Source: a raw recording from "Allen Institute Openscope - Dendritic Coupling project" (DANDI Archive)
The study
Awake, head-fixed mice, free to run on a wheel, watch Gabor-patch sequences or natural movies while a dual-beam two-photon mesoscope records two depths of a visual cortical area at once. It asks whether coupling between apical dendrites and cell bodies depends on how well visual input matches predictions.

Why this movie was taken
It is one recording of many, not chosen for its content, with movies in their habitual forward direction. Female mouse 655580 (Rbp4-Cre;Camk2a-tTA;Ai93, 106 days), lateromedial visual area; GCaMP6f in layer 5 pyramidal neurons brightens when calcium rises. Left: nominal depth 20 µm, aimed at apical dendrites. Right: 357 µm, aimed at cell bodies. Contrast is fixed but separate per panel (gamma 0.7); bright cells may ghost at the same spot in the other panel. Motion-corrected and denoised by the authors; 3 raw frames (9.5 Hz) averaged per frame, about 0.32 s; 0 to 50.12 s. Scale not recorded. Movies: 'worms' 0.7-9.8 and 10.8-19.8 s, 'Touch of Evil' 20.8-29.8 and 30.8-39.8 s, 'flower' 40.8-49.8 s, with 1 s blanks between. Running (cm/s, 2.5 s means): 3 11 4 0 0 0 0 8 3 8 6 10 6 4 20 18 0 0 0 2.

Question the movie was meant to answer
When and where does calcium change in each plane during familiar movies, and are changes in the two planes related?

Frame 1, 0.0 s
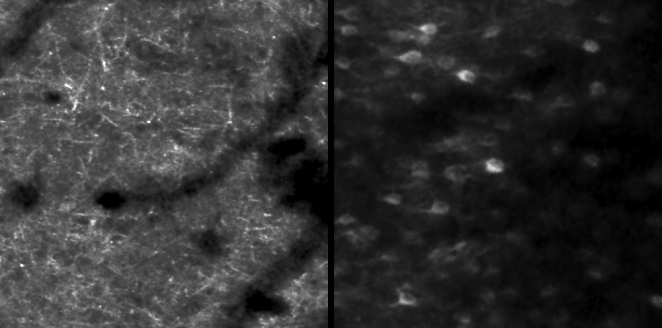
Layer 5 pyramidal neurons of the lateromedial visual area are being watched at both ends. Their cell bodies lie in the deep plane, and their apical tufts branch just under the brain surface in layer 1, where feedback and other long-range inputs arrive. In other work, spikes back-propagate up the apical trunk, while clustered tuft input can trigger local NMDA or calcium spikes that promote firing at the soma. The two compartments may therefore share calcium signals or act separately, and the experiment probes this with familiar movies.

At this moment the screen is blank, shortly before 'worms', and the mouse averages only about 3 cm/s over the first 2.5 s. The tuft plane is a dense mesh of thin, beaded processes with a few bright segments, interrupted by blood vessels that contain no GCaMP6f and shadow tissue beneath. In the deep plane, a few somata outshine many dim ones; several have darker centres, as expected when the sensor stays out of the nucleus. Some taper to one side, probably where a dendrite leaves a cell cut obliquely. Bright cells may be firing or may simply hold more sensor, which one frame cannot separate. Nor can any tuft branch be assigned to a soma, so this is the baseline for later changes.

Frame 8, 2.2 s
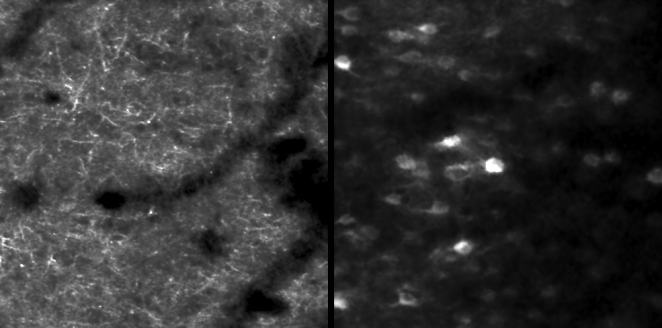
Layer 5 neurons are firing in sparse, staggered bursts, with calcium in the two planes rising at different times. In the tuft plane, a few branches light along a visible length by 0.3 s, before 'worms' begins; most fade by 1.3 s as others light, and these largely fade by 1.9 s. Whole segments brightening together fits either back-propagating spikes or local dendritic spikes; the frames cannot separate them.

In the deep plane, about ten mostly dim somata brighten together at 0.3-0.6 s. This small population event begins in the blank, so movie onset did not start it. One soma starts rising around movie onset, peaks near 1.3 s and is still elevated at 2.2 s. That is long for GCaMP6f after a single spike, so it probably fired repeatedly. A soma at the plane's edge stays bright similarly. Two somata bright at the start dim, so their brightness was partly activity.

At 2.2 s several neighbouring somata rise within one frame, perhaps sharing input from the movie, while the tuft plane is mostly quiet. Their own tufts may lie outside it, so this does not prove decoupling.

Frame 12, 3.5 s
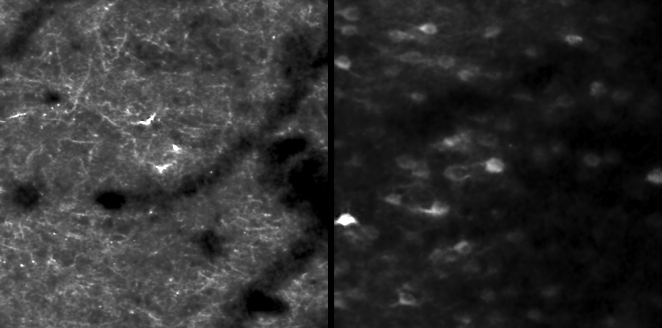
Activity passes to a different set of layer 5 neurons, while the tuft plane becomes more active in short, local episodes. The somata that rose together at 2.2 s fade over the next second, as GCaMP6f would after a brief burst, and the brightest central soma declines too. A soma at one edge of the plane climbs from 2.8 s, is very bright by 3.2 s and stays so, suggesting a strong burst. By 3.5 s another brightens along with its attached process, probably a dendrite sharing the calcium rise.

In the tufts, one cluster of branches peaks around 2.5-2.8 s, just as a dimmer soma at the opposite edge of the deep plane peaks, so those two could be partners. A long oblique branch lights at 2.8 s, then three separate short segments rise together from 3.2 s. These could belong to one neuron's tuft or share input. One lies over the central soma's position, but it rises as that soma dims, so a ghost is unlikely.

The very bright edge soma and these segments rise together, but one coincidence cannot link them. Mean running reaches 11 cm/s in this period, yet most cells stay dim, so any arousal effect is not uniform.

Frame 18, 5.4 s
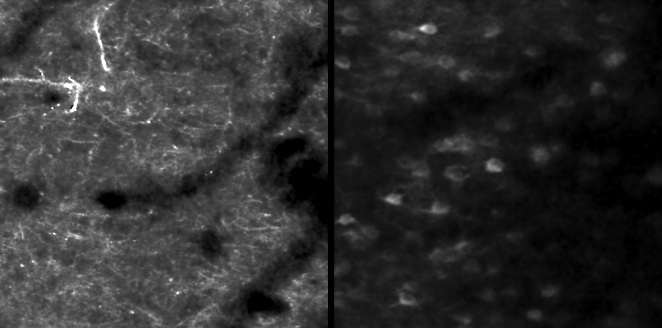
One or a few layer 5 neurons now drive the strongest tuft event so far, with no comparably strong rise among the visible somata. The earlier trio of tuft segments and the bright edge soma fade together between 3.8 and 4.4 s. Matching rise and decay makes a link somewhat more plausible, but one event still cannot prove it.

The tuft plane is then fairly quiet, apart from a few short segments near 4.7 s, until a long horizontal branch with side twigs, a hooked branch and a straight branch brighten strongly by 5.0 s. All are brighter still at 5.4 s. Their near-simultaneous rise and convergence on one area suggest sister branches of one tuft. The continuing climb fits a burst or a regenerative dendritic calcium event rather than one back-propagated spike.

Meanwhile, one soma flares at 4.1 s and fades, another peaks near 5.0 s, and two more rise modestly at 5.4 s. Any could be unrelated, and the parent soma may lie outside the deep plane.

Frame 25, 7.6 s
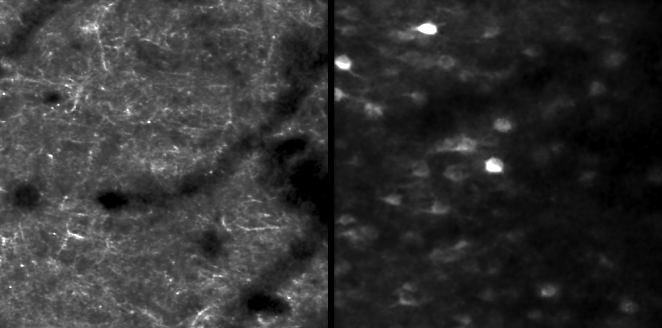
Three widely separated layer 5 neurons now fire strongly, nearly together, after the large tuft event has passed. That tuft event stays strong until 5.7 s, then all its branches fade in parallel and are near baseline by 6.9 s, supporting sister branches of one tuft. The three somata are still modest at 6.3 s but intensely bright by 6.9 s, and calcium also fills a dendrite leaving the one at the plane's edge. This lag of over a second is too long for the tuft event to have triggered them directly.

They remain bright at 7.6 s, probably from repeated spikes, though display saturation hides their peaks. A separate horizontal tuft branch is bright by 6.9 s and mostly fades by 7.6 s, so it may share their input or belong to one of them. At 7.6 s a second, weaker group of somata rises while other short tuft segments light. Shared drive from 'worms' is possible; mean running has dropped to 4 cm/s, so faster running is an unlikely cause.

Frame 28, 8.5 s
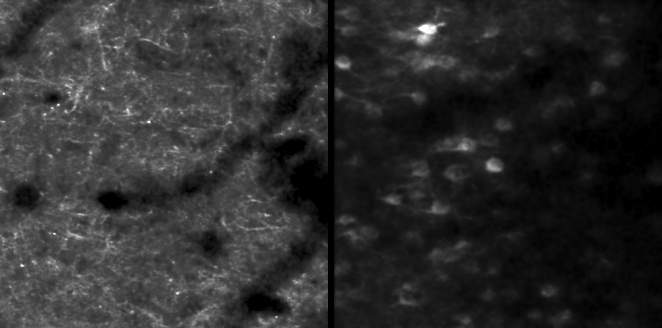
Two groups of layer 5 neurons are winding down at different stages, while a few others keep firing or start. Two of the three intensely bright somata dim steadily from 7.6 to 8.5 s, as expected when a burst ends and GCaMP6f releases calcium. The third stays very bright, probably still spiking, and an adjoining soma and a fine process beside it brighten by 8.5 s.

The weaker second group peaks near 7.9 s, about 7 s into 'worms'. It includes a soma with a long bright process and several dimmer, well-separated somata, and mostly fades by 8.5 s. Three separated tuft segments also peak at 7.9 s and drop over the same period, a closer match in time than the earlier large tuft event offered. Shared input or back-propagation could each explain it, but no branch can be traced to a soma. By 8.5 s the sampled tufts are almost silent, so the somata still active have no visible tuft counterpart.

'Worms' continues, but mean running is now 0 cm/s; falling arousal might contribute to the decline, though the new risers argue against uniform suppression.

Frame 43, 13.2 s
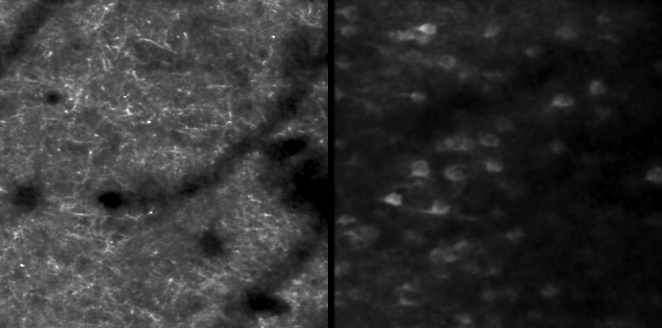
Layer 5 firing becomes sparser but does not stop as 'worms' ends, the blank passes and 'worms' restarts at 10.8 s. The strongest soma and the bright central one dim over several seconds, slower than GCaMP6f decay after a single burst, so they probably kept spiking at falling rates. Late in the clip, the soma adjoining the strongest one and an upper neighbour peak at 8.8-9.1 s, and a squarish soma in the central group flares by 9.5 s and partly fades. The sampled tufts stay almost silent through this.

A soma with a thin dendrite brightens weakly at 9.1 s, then rises from 10.7 s, peaks at 11.0 s and has lost most of that rise by 11.7 s. The second rise spans the restart, so onset or spontaneous input could explain it. In the tufts, an oblique branch, a hooked neighbour and a small spot light together at 11.0 s, peak at 11.3 s and fade by 12.0 s. They overlap this soma's burst, so a pairing is plausible, but one event cannot establish it.

Both planes are then nearly quiet, with only a few somata edging up by 13.2 s. Mean running remains zero, so these neurons do not need locomotion to become active.

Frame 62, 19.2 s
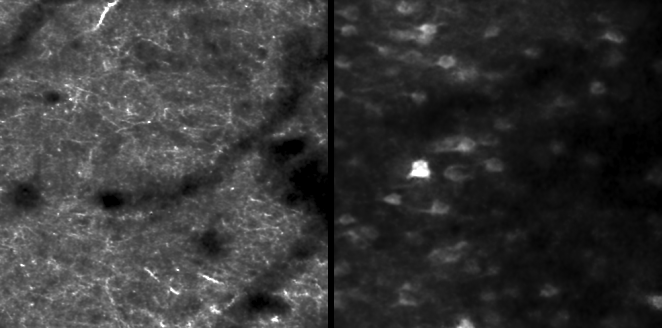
Layer 5 neurons fire mostly one at a time until about 17 s, then both planes become more active late in the second 'worms', and part of that activity repeats the first showing. Calcium rises modestly in the squarish soma at 14.2 s, then strongly in a tapered neighbour at 15.1 s, which dims by 16.4 s, as after a short burst. The tuft plane stays quiet through this, so a strong somatic event need not show in the tufts sampled here.

At 17.7-18.0 s the soma with the long process and the separated partners that fired with it at 7.9 s flare together again, about 7 s into the clip as before. Two of the same tuft segments light with them. The same cells, branches and moment point to input locked to the clip rather than chance, though two showings cannot tell its pictures from its timing.

The group mostly fades by 19.2 s. The squarish soma is then intensely bright, as it was more weakly late in the first 'worms', another soma rises at the plane's edge, and a long tuft branch and several separate segments light strongly. Shared drive or back-propagation could explain these. Mean running rises from 0 to 8 cm/s and may add to this, but the group's first flare came as the mouse stopped.

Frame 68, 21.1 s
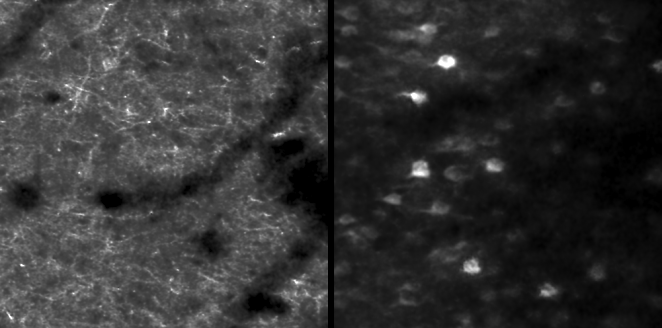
Layer 5 neurons keep firing through the blank, and a different set switches on as 'Touch of Evil' begins at 20.8 s. One soma starts rising by 19.5 s, before 'worms' ends, and its display saturates by 19.9 s. A dip at 20.2 s and a renewed rise suggest separate bursts. A group of tuft branches brightens over the same first rise, holds until 20.5 s and is mostly faded by 21.1 s. Since the soma dims only slightly later, they could belong together, but nothing traces one to the other.

The squarish soma dims, then climbs again during the blank alongside another soma, both high at 20.5 s. Any tie to 'worms' content is therefore weak for this cell: clip offset or spontaneous input could also drive it. Other tuft branches peak briefly at 20.5 s, with no traceable parent.

Two deep somata rise from 20.8 s, and the soma with the thin dendrite flares by 21.1 s. It also rose as the second 'worms' began, so it has now fired within about half a second of two successive clip starts, with different movies. That fits an onset-linked response. Mean running falls to 3 cm/s, making increased locomotion an unlikely driver.

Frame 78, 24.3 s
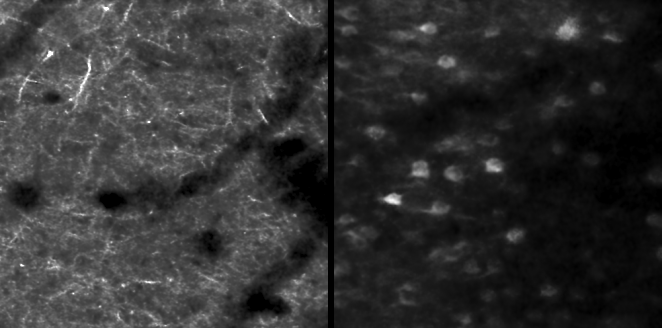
The layer 5 neurons active at 'Touch of Evil' onset are winding down, and activity passes through other cells before both planes rise together. The dendrite-bearing soma stays bright until 21.8 s, then fades by 22.7 s along with its process, as after a brief burst. A soma at the plane's edge and a patch of tuft branches are both bright at 21.8 s and weaker by 22.7 s. The same soma and the same patch brightened together at 2.5-2.8 s, so this recurring pair is the best candidate so far for one neuron's two ends, though shared input could also repeat.

The dim, dark-centred central soma jumps by 23.0 s, saturates by 23.3 s and is nearly back down by 24.3 s, consistent with a short, intense burst. The sampled tufts show no comparable event at its peak, another strong somatic event without an obvious tuft partner.

By 24.3 s a long oblique branch and neighbouring segments light strongly, probably too late to be this burst's direct echo. Two central somata rise and another, active at 22.7 s, brightens again. Shared movie input is possible, as is arousal: mean running climbs from 3 to 8 cm/s.

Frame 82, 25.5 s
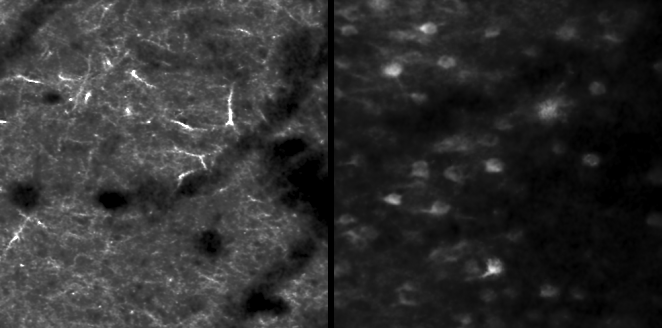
Layer 5 tufts now fire in two successive waves, each overlapping the rise of different somata. The oblique branch from 24.3 s fades as a new set of nearby branches, plus a separate branching process below the vessel, lights at 24.9 s and strengthens at 25.2 s. A second group beside the large vessel follows: one branch rises at 25.2 s, and its neighbours join strongly by 25.5 s. The stagger suggests at least two tufts, each carrying calcium through several branches, probably from back-propagated bursts or dendritic spikes.

In the deep plane, the central soma peaks at 24.6-24.9 s and declines. Another soma starts at 24.9 s and is bright by 25.2 s, matching the first wave; two more rise at 25.2-25.5 s, matching the second, one filling a short dendrite. Soma-tuft coupling or shared movie input could explain this. One first-wave segment lies near that soma's matching position, so a ghost is possible there, but not for the spread-out branches. Mean running is little changed, 8 then 6 cm/s.

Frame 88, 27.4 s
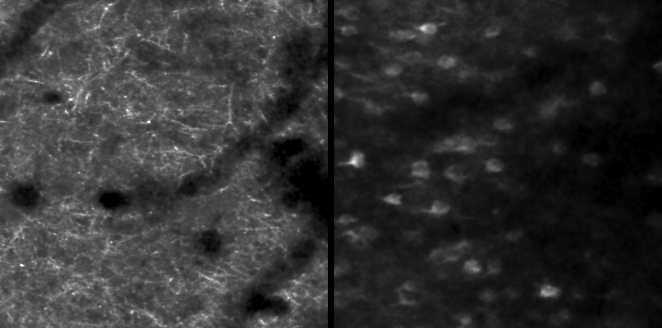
The second tuft wave ends and an edge soma then fires strongly, so the two planes come apart again. Branches beside the large vessel stay bright until about 26.2 s, fade together by 26.8 s and are near baseline by 27.4 s, supporting one tuft or a tightly co-active group. The first-wave branches drop sooner, as expected for separate tufts. The soma with the short dendrite fades on almost the same schedule as the second wave, making it a plausible partner; a blurrier soma and a third fade too, so timing cannot pick the parent.

The edge soma begins faintly at 25.8 s, is bright by 26.2 s, and fills its dendrite with calcium until 27.1 s before easing. This probably reflects repeated spikes, since a single spike would decay sooner. Tuft activity is then limited to brief short segments, so its tuft may be unsampled or weakly invaded. By 27.4 s two lower somata are rising, while 'Touch of Evil' continues and mean running stays at 6 cm/s.

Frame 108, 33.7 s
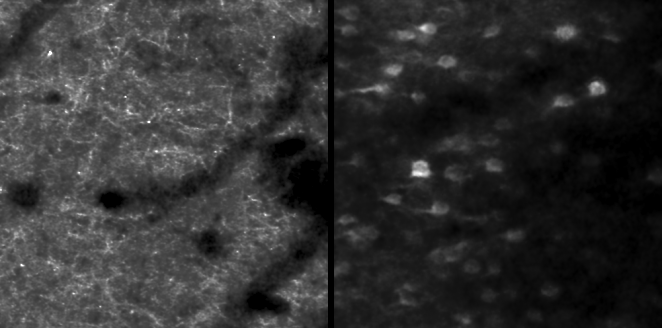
Layer 5 neurons hand strong activity from cell to cell across the clip boundary, while the sampled tufts stay comparatively quiet. At 27.7 s the soma with the long process and the partners that fired with it at 7.9 and 17.7 s flare together again, about 7 s into a clip, but now in 'Touch of Evil'. Their input therefore cannot be specific to 'worms'; elapsed time in the clip, or a visual change common to both clips, could supply it.

The soma with the thin dendrite peaks with them at 28.1 s. From 29.0 s a second set rises: an upper soma also active late in the first 'worms' saturates by 29.3 s, with its neighbour, the squarish soma and a central one. Only short tuft segments accompany them. The thin-dendrite soma dims, starts to recover at 30.6 s, in the blank, and peaks at 30.9 s. It has now fired around three successive clip starts, so its response is onset-linked or anticipatory.

A dark-centred soma saturates near 32.2 s. By 33.7 s the squarish soma is bright, another has filled its long dendrite, and several distant somata are up, again with only short tuft segments. Mean running falls from 10 to 4 cm/s, so faster locomotion is an unlikely cause.

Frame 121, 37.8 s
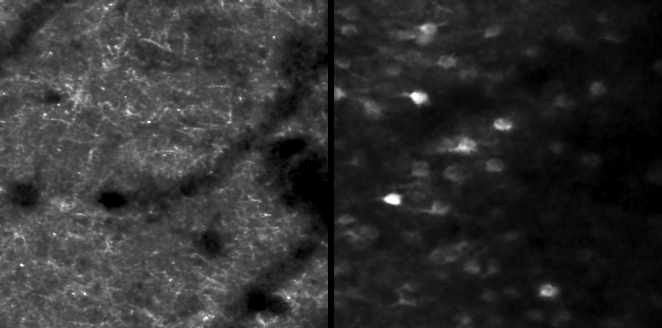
Layer 5 neurons fire one after another in brief bursts, then a familiar group switches on together, while the tufts contribute one clear event early on. The squarish soma fades by 35.0 s. At 34.4 s, one soma flares as a vertical tuft branch and several branches beside the vessel light; most are gone by 35.0 s. The same branches formed the second wave at 25.5-26.2 s, which supports one tuft or a tightly co-active set. This soma was not bright then, so the vertical branch over its matching position is not a ghost, and the cell is a less likely parent. The soma with the short dendrite, a partner then, is dim now, so that pairing weakens too.

Two other somata peak at 35.0-35.3 and 35.9 s, then the tapered soma of 15.1 s saturates by 36.9 s and stays bright, probably spiking repeatedly. The fuzzy tuft patch that rises with it sits at its matching position, so it may be a ghost.

By 37.8 s the group that fired about 7 s into the three earlier clips fires again, joined once more by the thin-dendrite soma, with only faint tuft spots. Mean running climbs from 4 to about 20 cm/s, but the group has fired at this point at much lower speeds, so arousal is not needed.

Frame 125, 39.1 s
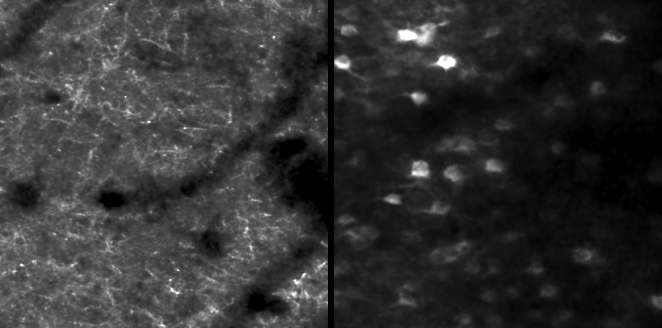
Layer 5 neurons first wind down from the last group's firing, then another set switches on in both planes almost at once. The thin-dendrite soma stays near saturation until about 38.5 s, suggesting continued spiking, while the tapered soma and the rest of the group fade sooner. One central soma and the neighbour of the upper soma rise at 38.8 s. By 39.1 s at least five more jump within one 0.32 s frame, including two saturated cells, the squarish soma and an edge cell whose dendrite fills with calcium.

Tuft branches beyond the large vessel, plus several separate segments, light in that same frame. They are spread out and do not match the bright somata in position, so ghosts are unlikely. The moment is about 8.3 s into the clip. The upper soma, its neighbour and the squarish soma also rose at this point of the first 'Touch of Evil' (29.0 s), and some of the same tuft segments lit then or late in the second 'worms' (19.2 s). A partly repeating late-clip drive is therefore more likely than one cell's back-propagated burst, though other members are new. Running was already about 18 cm/s on average, so running alone does not explain the sudden onset.

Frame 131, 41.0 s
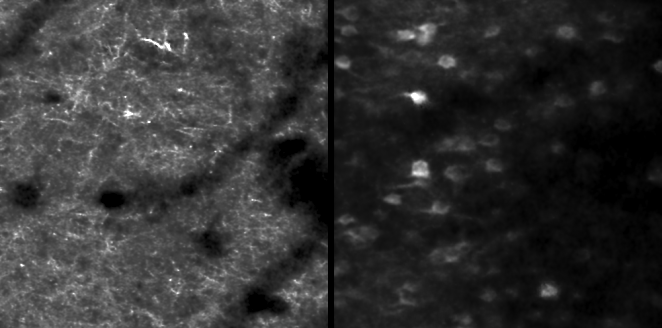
Layer 5 neurons from the last synchronous group wind down, and new tuft and somatic events take over around the switch to 'flower'. The tuft branches beyond the large vessel fade quickly, but three saturated somata stay bright until about 40.0 s and then dim, probably because repeated spiking ends. A vertical tuft branch, a distant horizontal one and a bright spot peak at 39.7-40.0 s and largely fade by 40.3-40.7 s. All three also lit together at 0.3-0.6 s, which supports one tuft or a tightly co-active set, but nothing traces them to a soma.

During the blank the squarish soma climbs again, peaking at 40.3 s with a process just below it, probably its dendrite or a neighbour's. In the frame spanning 'flower' onset at 40.8 s, the thin-dendrite soma starts rising, as it has around each of the last three clip starts, and is very bright by 41.0 s. The oblique branch, its hooked neighbour and the small spot that lit after 'worms' restarted light with it again. The soma's equally strong bursts at 21.4, 28.1, 30.9 and 38.1 s came without comparable brightening of that branch, so common onset drive may explain the overlap better than one shared cell. Mean running falls from 18 to 0 cm/s, so faster locomotion is an unlikely cause.

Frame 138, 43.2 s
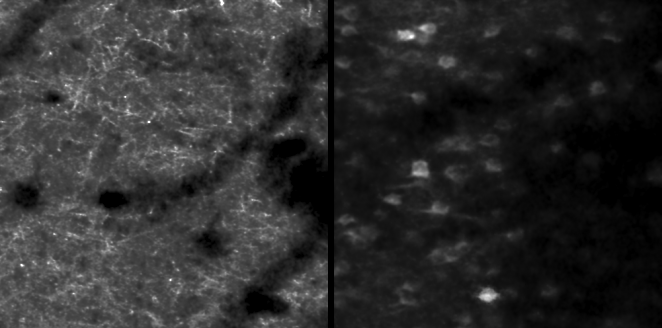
Layer 5 tufts carry two further waves early in 'flower', and the somata change over with only partial overlap. The oblique and hooked branches from 41.0 s weaken by 41.6 s as a second set takes over: a wavy branch, its twig and a separate oblique branch brighten at 41.3-41.6 s and have largely faded by 42.2 s. A short stretch on the wavy branch's course was bright earlier, which could look like calcium spreading along it. But that stretch began rising with the first oblique branch, and the two also lit together at 11.0-11.3 s. It therefore probably belongs to the first set, and the apparent spread is better read as a handover between two overlapping tufts.

The thin-dendrite soma dims meanwhile; the squarish one stays moderately bright, and a faint soma rises and fades with the second wave, making it a possible but unproven partner.

At 42.6 s, separated branches at the tuft plane's edge light. Two of them also lit together at 25.8-26.2 s, consistent with one tuft or shared input. A soma flares one frame later and another climbs from 42.6 s to a bright peak at 43.2 s, while those branches ease. Mean running is zero, so locomotion is not required.

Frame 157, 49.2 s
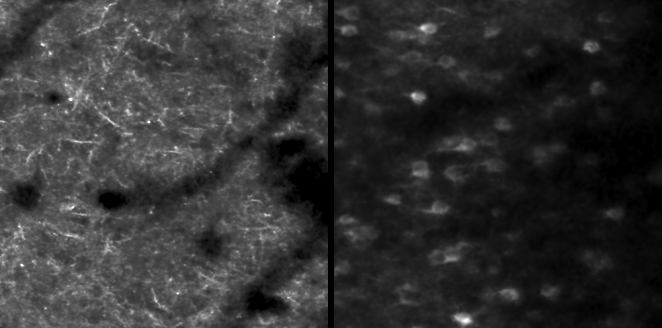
Layer 5 neurons produce one brief event in both planes, fall almost quiet, then become active again as 'flower' nears its end. The lower soma that was bright at 43.2 s is dim by 44.1 s, suggesting a short burst. At 43.8-44.1 s, several branches beside the large vessel light strongly as a dark-centred soma and an edge soma flare; the branches and the dark-centred soma are near baseline by 45.1 s. The branches lie around that soma's matching position, and their thin, spread-out shapes argue against a ghost. It is a plausible parent, but shared input fits too.

The tufts stay quiet while another edge soma becomes very bright at 47.3 s. At 47.6-47.9 s the soma with the long process and its separated partners fire together for the fifth time, again about 7 s into the clip. They have now done so in 'worms', 'Touch of Evil' and 'flower', so movie identity does not gate them; elapsed time or a visual change common to the clips remains possible. Only faint tuft spots accompany them, and the thin-dendrite soma follows at 48.5-48.9 s.

By 49.2 s a few other somata and scattered tuft branches are just starting to brighten. Mean running is only 2 cm/s, so strong locomotion is not needed.

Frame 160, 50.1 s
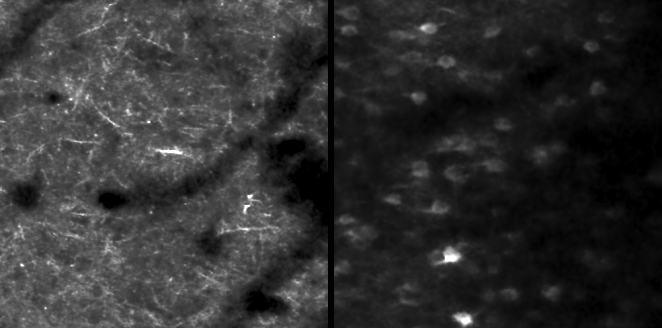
Layer 5 tufts carry their most extensive activity of the movie as 'flower' ends, in two staggered waves that overlap different somatic time courses. Several branches already starting at 49.2 s, including an oblique, a horizontal and a hooked one, brighten together by 49.5 s and are much dimmer by 50.1 s. Their parallel course, and the fact that an oblique and a horizontal branch at the same places also lit together at 2.8 s, suggest one neuron's tuft or a tightly co-active set. A fuzzy soma and a lower soma peak with them and fade, making them possible partners.

Another soma jumps to saturation with its attached dendrite at 49.5 s and stays bright, probably from a strong burst. A second tuft set, a short horizontal segment and branches beyond the vessel, is strong by 49.8 s and persists with it. Back-propagation could link them, and their positions argue against a ghost, but no path is traceable.

These rises begin before the clip ends at 49.8 s, so offset did not start them. 'Worms' and 'Touch of Evil' also drew late activity at about this point, but from largely different cells, so membership of the late wave changes with the clip or from moment to moment. Across this movie, the planes sometimes change together, but strong events often lack a visible partner.

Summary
Layer 5 pyramidal neurons receive local input near their cell bodies and long-range input on apical tufts in layer 1. In other work, spikes travelling up the trunk and local dendritic spikes both raise tuft calcium. Here, activity passed among small sets of neurons while most visible somata stayed dim. Some of it was locked to the clips. At least five separated somata fired together about 7 s into every clip (7.9, 17.7, 27.7, 37.8, 47.6-47.9 s), whichever movie was playing, with a few tuft segments repeating more weakly. A partly overlapping set fired about 8.3 s into both 'Touch of Evil' showings (29.0, 39.1 s), and a thin-dendrite soma fired around four successive clip starts. Other events were not repeated: a large tuft event at 5.4 s, probably one neuron's branches; two tuft waves at 24.9-26.2 s; a joint event at 44.1 s; and the broadest tuft activity at 49.5 s. Cells also fired in blanks and while mean running was zero.

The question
Partly. The movie shows when and where calcium changes: brief tuft events, each confined to one set of branches, and staggered somatic bursts, throughout clips and blanks, with some cells tied to a fixed time in the clip. The planes sometimes change together (25.2-26.8, 39.1, 44.1, 49.5-50.1 s), which fits back-propagation, dendritic spikes driving somata, or shared input. The strongest hint of one neuron's two ends is an edge soma and tuft patch that brightened together twice (2.5-2.8, 21.8 s). Other pairings failed on repetition: the branches of 25.5 s lit again at 34.4 s with a different soma. The planes also change apart: tufts without a comparable soma at 5.0-5.4 s, somata without comparable tufts at 15.1, 23.3 and 47.3 s. In mouse V1, almost all tuft events were also visible in the soma, while about 40% of somatic events faded on the way to the tuft [PMC6974354], so a lone tuft event probably has an unseen parent, and a lone somatic one may be unsampled or attenuated. No branch can be traced here, so mismatches do not prove decoupling, nor coincidences coupling. At about 0.32 s per frame, the direction of signalling is unresolved. Running is not needed for the 7 s response; other locomotor effects remain untested.

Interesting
First, the same somata fired about 7 s into five clips of three different movies. A visual change common to the clips could drive them, or they may track elapsed time or anticipate the end. I am confident of the timing, not the cause. Clips cut short, lengthened or started midway, with eye and pupil tracking, would separate these.

Second, tuft branches recur in fixed sets: one set at 25.5 and 34.4 s, another at 0.3-0.6 and 39.7 s, an oblique branch with a hook and spot at 11.0-11.3 and 41.0 s. They are probably branches of single neurons; sibling branches are highly correlated in mouse V1 [PMC6974354]. My confidence is moderate, because neighbours sharing input could also recur. Tracing a tuft to its soma in sparsely labelled tissue would test it.

Third, the squarish soma fired repeatedly, late in four clips, earlier in some, and in blanks (20.5, 40.3 s), without the strict timing of the 7 s group. It may be intrinsically excitable or follow internal state. I am confident of the recurrence, not the cause. Many repeats, grey-screen periods and pupil tracking would test this.

